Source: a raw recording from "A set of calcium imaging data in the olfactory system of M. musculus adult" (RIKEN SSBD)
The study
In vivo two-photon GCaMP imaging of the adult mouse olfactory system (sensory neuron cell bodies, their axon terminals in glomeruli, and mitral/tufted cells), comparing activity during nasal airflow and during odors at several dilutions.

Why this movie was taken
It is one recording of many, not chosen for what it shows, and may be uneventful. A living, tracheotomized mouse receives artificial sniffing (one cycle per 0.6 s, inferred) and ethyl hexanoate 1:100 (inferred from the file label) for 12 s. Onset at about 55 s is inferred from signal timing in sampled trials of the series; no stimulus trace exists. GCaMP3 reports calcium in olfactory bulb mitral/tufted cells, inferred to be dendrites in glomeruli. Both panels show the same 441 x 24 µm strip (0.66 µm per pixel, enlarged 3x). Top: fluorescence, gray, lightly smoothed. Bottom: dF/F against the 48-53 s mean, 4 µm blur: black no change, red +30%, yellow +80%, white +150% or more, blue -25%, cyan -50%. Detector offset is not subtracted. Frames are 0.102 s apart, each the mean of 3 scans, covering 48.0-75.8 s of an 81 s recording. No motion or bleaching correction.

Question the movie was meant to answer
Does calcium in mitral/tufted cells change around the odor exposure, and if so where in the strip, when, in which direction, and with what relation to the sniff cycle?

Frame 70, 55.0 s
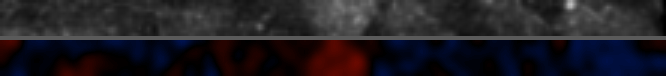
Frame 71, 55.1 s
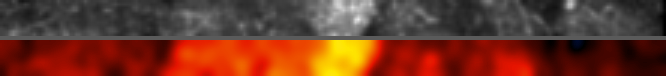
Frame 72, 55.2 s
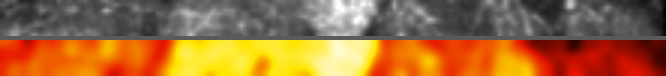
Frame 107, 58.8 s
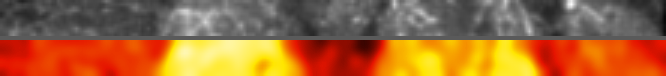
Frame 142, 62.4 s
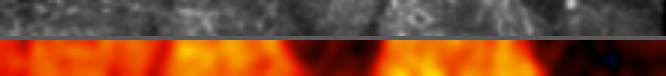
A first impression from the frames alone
The first glomerulus to respond shuts down after about three sniffs while adjacent glomeruli keep answering every sniff. Seen: the brightest tuft leads at 55.0 s, is at the display ceiling by 55.9 s, falls to about +40% by 57.5 s and +20% by 58.8 s, and is near baseline by about 63 s. Tissue on both sides keeps pulsing across sharp borders. From the notes: its pre-odor sniff rhythm also nearly disappears until after 71 s, and three repeat trials show the same course. Odor loss or a focus change shared with its neighbours does not fit. Established: strongly driven sensory neurons can adapt or enter depolarization block, and periglomerular cells can inhibit axon terminals and tufts. Inference: the earliest, probably highest-affinity glomerulus may be the one that high concentration silences, so 'first in, first out' would convert concentration into response duration. Losing the airflow rhythm suggests that the input itself is lost, not only the odor component.

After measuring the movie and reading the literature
Odor briefly excites, then silences, two glomeruli
In four repeats in one mouse, a strong 12-second odor made two of six measured patches of the olfactory bulb light up for two to four seconds and then go quiet, losing most of their normal pulse with each sniff until about two to five seconds after the odor, while neighbouring patches kept pulsing.

The tests that would settle the cause (axon terminals, weaker odor, blocked inhibition, air alone) could not be run here; what follows is a confirmed observation with an untested mechanism.

Each glomerulus gathers the axons of one type of nasal sensory neuron, and such neurons can respond to airflow as well as odor. In this strip, ethyl hexanoate drives six measured regions, and two of the six then shut down in all four trials from one animal.

The brightest tuft brightens at least fourfold from about 55.1 s (the display clips its peak), falls to half by 57.2 s and a fifth by 57.9 s, and is at its pre-odor level at 63-67 s. Its sniff rhythm, about 7% before odor, is 1-1.5% then and under 1% at 67-71 s, although fluorescence is near baseline; it returns after 71 s, only partly. Four other regions pulse at 21-33% in the same window. Both halves of the tuft show the loss in a band-pass measure that assumes no fixed frequency or phase, borders are 4-11 um wide, and drift is at most 1.5 um. Averaging, smoothing and display scaling apply equally to the pulsing neighbours and do not explain it.

The first reader missed a second tuft, at the right end. Its main rise comes 0.6 s later, it is down to a fifth by 59.9 s, loses its rhythm, and from about 69 s rebounds above its earlier level.

Several measurements go against the first reader's account. A late responder shuts down too, while regions starting within 0.06 s of the leader, a gap shorter than one frame, do not. The left neighbour reaches +3.7 to +4.2 and keeps pulsing, so strength alone does not decide, and it too fades by about two thirds.

Reduced sensory input through adaptation or spike failure remains the best explanation, at about 55%: odor and sniff signals go together and stay low past the odor. Inhibition within the bulb is a serious rival at about 33%, because the first tuft recovers as its neighbours quieten, and blocking glutamate receptors reduced adaptation in one study.

The nearest paper I opened, PMC8059884, already shows glutamate responses becoming strongly adapting at higher concentration, differently between glomeruli. A 2009 paper cited for peripheral adaptation could not be opened (described), nor could the probable source paper, whose Figure 5/S5 may plot these trials. What is left as new is narrow: the pre-odor sniff rhythm is lost and later returns in the same two tufts. Imaging axon terminals and tufts together, across dilutions, would decide the cause.

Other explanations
1. Inhibition inside the bulb (presynaptic on axon terminals, or lateral onto tufts): about 33%. For: B recovers as A, C and D fade after 67 s; E dips slightly below baseline; A is strongly driven yet not silenced; ionotropic glutamate block reduced adaptation of the glutamate signal in mouse glomeruli (PMC8578712); PMC8474650 concludes the bulb adds to adaptation. Against: E recovers from 69 s while C is still raised; GABA-B block in PMC8578712 changed gain, not inhalation dynamics.
2. Failure in the mitral/tufted cells or at the first synapse: about 10%. Calcium is at baseline, not held high, which disfavours sustained dendritic block; synaptic depression is not excluded.
3. Indicator or display saturation: under 1% for the silence. Clipping affects the peak only; the silence is measured at baseline F with no black-clipped pixels.
4. Focus, motion or bleaching: about 1%. Shift at most 1.5 um, borders 4-11 um, 4 of 4 trials. Axial shift was not measured directly.
5. Loss of odor or sniff delivery: under 1%. L, A, C and D keep pulsing to about 67 s.
6. Residual B rhythm (0.012-0.015), within about 40 degrees of the neighbours and about 5% of their size, may be leakage or a small real remnant; not separated.

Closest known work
Nearest opened: PMC8059884 (Moran, Eiting & Wachowiak 2021; passages), glutamate onto mouse mitral/tufted dendrites. Same: steady inhalation-locked responses become strongly adapting at higher concentration, differently between glomeruli; suppression comes with reduced glutamate. Differs: odor 2-8 s; passages read do not describe loss and return of a pre-odor sniff rhythm.
PMC6666444 (Lecoq, Tiret & Charpak 2009; not openable). As cited in PMC5719977: 4 s stimuli, adaptation of sensory axons explains glomerular adaptation. Possibly closer still; not checked.
PMC8578712 (passages): drug tests bearing on rival 1.
PMC5719977 (passages): mitral cells adapt to about 50% by 15 s; slower and milder.
PMC8474650 (passages): bulb contributes to adaptation.
PMC11908152 (passages): output falls at high concentration, said not to be rapid adaptation; different.
PMC7335155 (passages): odor antagonism; different question.
Left as new: the loss and delayed return of the pre-odor sniff rhythm in the same tufts, with rebound in E.

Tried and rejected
- Saturation, lateral drift, delivery loss, frequency or phase slip hiding the rhythm: rejected. No repeated frames.
- Processing: display gamma was inverted; 3-scan averaging (0.1 s) samples a 0.6 s cycle about six times and applies equally to pulsing neighbours; smoothing blurs borders by a few um but cannot silence one tuft. The uncorrected detector offset scales dF/F but cannot remove a rhythm at unchanged F.
- 'First in, first out' and 'strongest fails': not supported (E late, A strong).
- E's antiphase rhythm at 57.5-60 s (about 170-180 degrees from D, 4 of 4) as proof of block: not accepted, since L, which does not shut down, is also antiphase to D after odor in 4 of 4.
- Not runnable: other dilutions, axon terminals, blockers, odor-free control, axial focus.
- All ten literature searches were used; none found mouse depolarization block tied to loss of the airflow rhythm, a weak negative.

